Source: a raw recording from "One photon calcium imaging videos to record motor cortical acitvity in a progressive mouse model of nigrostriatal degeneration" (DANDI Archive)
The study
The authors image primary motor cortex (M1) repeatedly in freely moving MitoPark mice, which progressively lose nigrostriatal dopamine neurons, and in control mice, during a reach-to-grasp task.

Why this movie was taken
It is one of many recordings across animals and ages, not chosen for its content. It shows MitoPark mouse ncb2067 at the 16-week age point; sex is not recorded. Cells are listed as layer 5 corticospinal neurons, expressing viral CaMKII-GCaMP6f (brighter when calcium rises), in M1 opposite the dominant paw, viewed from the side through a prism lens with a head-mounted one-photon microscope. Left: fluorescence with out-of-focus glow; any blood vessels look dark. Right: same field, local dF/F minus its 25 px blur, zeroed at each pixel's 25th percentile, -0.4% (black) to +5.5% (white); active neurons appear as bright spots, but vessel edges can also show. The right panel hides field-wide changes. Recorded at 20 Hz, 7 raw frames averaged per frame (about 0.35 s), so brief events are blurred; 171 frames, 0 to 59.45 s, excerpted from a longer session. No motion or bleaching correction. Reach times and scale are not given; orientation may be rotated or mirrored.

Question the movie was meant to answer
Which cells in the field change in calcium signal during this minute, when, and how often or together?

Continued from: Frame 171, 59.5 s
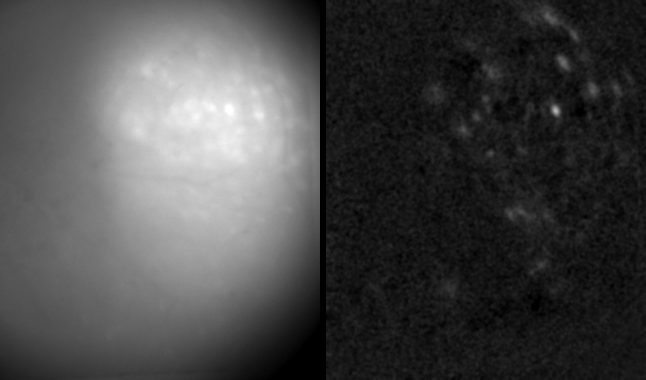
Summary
Layer 5 corticospinal neurons turn cortical and thalamic input into spikes sent to the spinal cord. Calcium enters with those spikes, so GCaMP6f reports each cell's recent firing. Over this minute, small and changing sets of neurons were active. The teardrop neuron led at 0 s and then declined steadily, to half by about 5.5 s, while a source at its blunt end took over from 6 to 13 s. Two other neurons rose together near 5 s and halved by 8 s. Activity thinned near 17-18 s, then spread from 19.6 s to its broadest extent at about 22-24.5 s, with some eleven strongly active sources. Another group ramped up from 26 s, and at least seven of its members peaked together at 28.0 s before fading at different rates. After a lull near 33-35 s, a source at the cluster margin climbed to saturation by 36.4 s. Three separated sources peaked near 42.7 s, a brief single burst followed at 45.8 s, and far-side neighbours took turns from 47 to 57 s. By 59.5 s most signals were weak. Starts often overlapped, but endings were mostly independent, which suggests partly shared input shaped by each cell's own drive.

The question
Partly answered. The strongest cells can be placed and timed: the teardrop neuron (falling from 0 s, a quarter of its opening level by 9 s), its blunt-end neighbour (peak 9.8 s), the outer-edge neuron (peak 10.8 s), the neuron just across the vessel (20-27 s), the lower-edge neuron (27-30 s) and the margin source (35-39 s). Several cells clearly fired again at the same place: the neuron just across the vessel at about 6, 20-27 and 55 s, its elongated neighbour at 19-24 and 57 s, the lower-edge neuron at 6 and 28 s, and the neuron beyond the vessel at 2 and 43 s. A small source across the vessel brightened about nine times between 34 and 54 s, but slight offsets mean two overlapping cells may have contributed. The broadest co-activation was at 22-24.5 s. The tightest was at 28.0 s, when more sources peaked together than randomly shifted traces would give. There was no visible population-wide burst, although the dF/F panel would hide a field-wide rise. Pairs that fired together once did not always do so again. Exact counts are not possible, because adjoining sources overlap and motion affects weak signals, especially at the far tissue edge.

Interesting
1. Several neighbours hand over activity within about a second, as the lower-edge pair does at 26.6-27.3 s. Closely spaced corticospinal cells may receive differently timed input or inhibit each other through interneurons. I am moderately sure they are separate cells. Motion correction, source extraction and testing whether the order repeats across reaches would check this.

2. Signals typically take about 1.4 s to halve, ranging from 0.5 to nearly 4 s, longer than a GCaMP6f transient after a short burst. Tapering spike trains are likely, and the wide range argues against one fixed clearance rate, but slow clearance or indicator buffering is possible. Of two control recordings, one had similar decays and the other faster ones, so this cannot be assigned to dopamine loss. I am moderately sure of the timing, less of the cause. Cell-attached recording during imaging could separate these.

3. Thin processes extend in much the same direction from several active cells, at 15.0-15.7, 51-52.5 and 57.7-58.1 s, the way the teardrop neuron tapers. They are probably apical dendrites carrying calcium; in visual cortex, layer 5 trunk and soma signals are tightly coupled [PMC6974354]. My confidence is moderate for these, but low for the curved strands near the far edge, where tissue motion also makes streaks. Motion-corrected two-photon imaging of sparsely labelled cells could test whether they are dendrites and whether they ever activate apart from their somata.

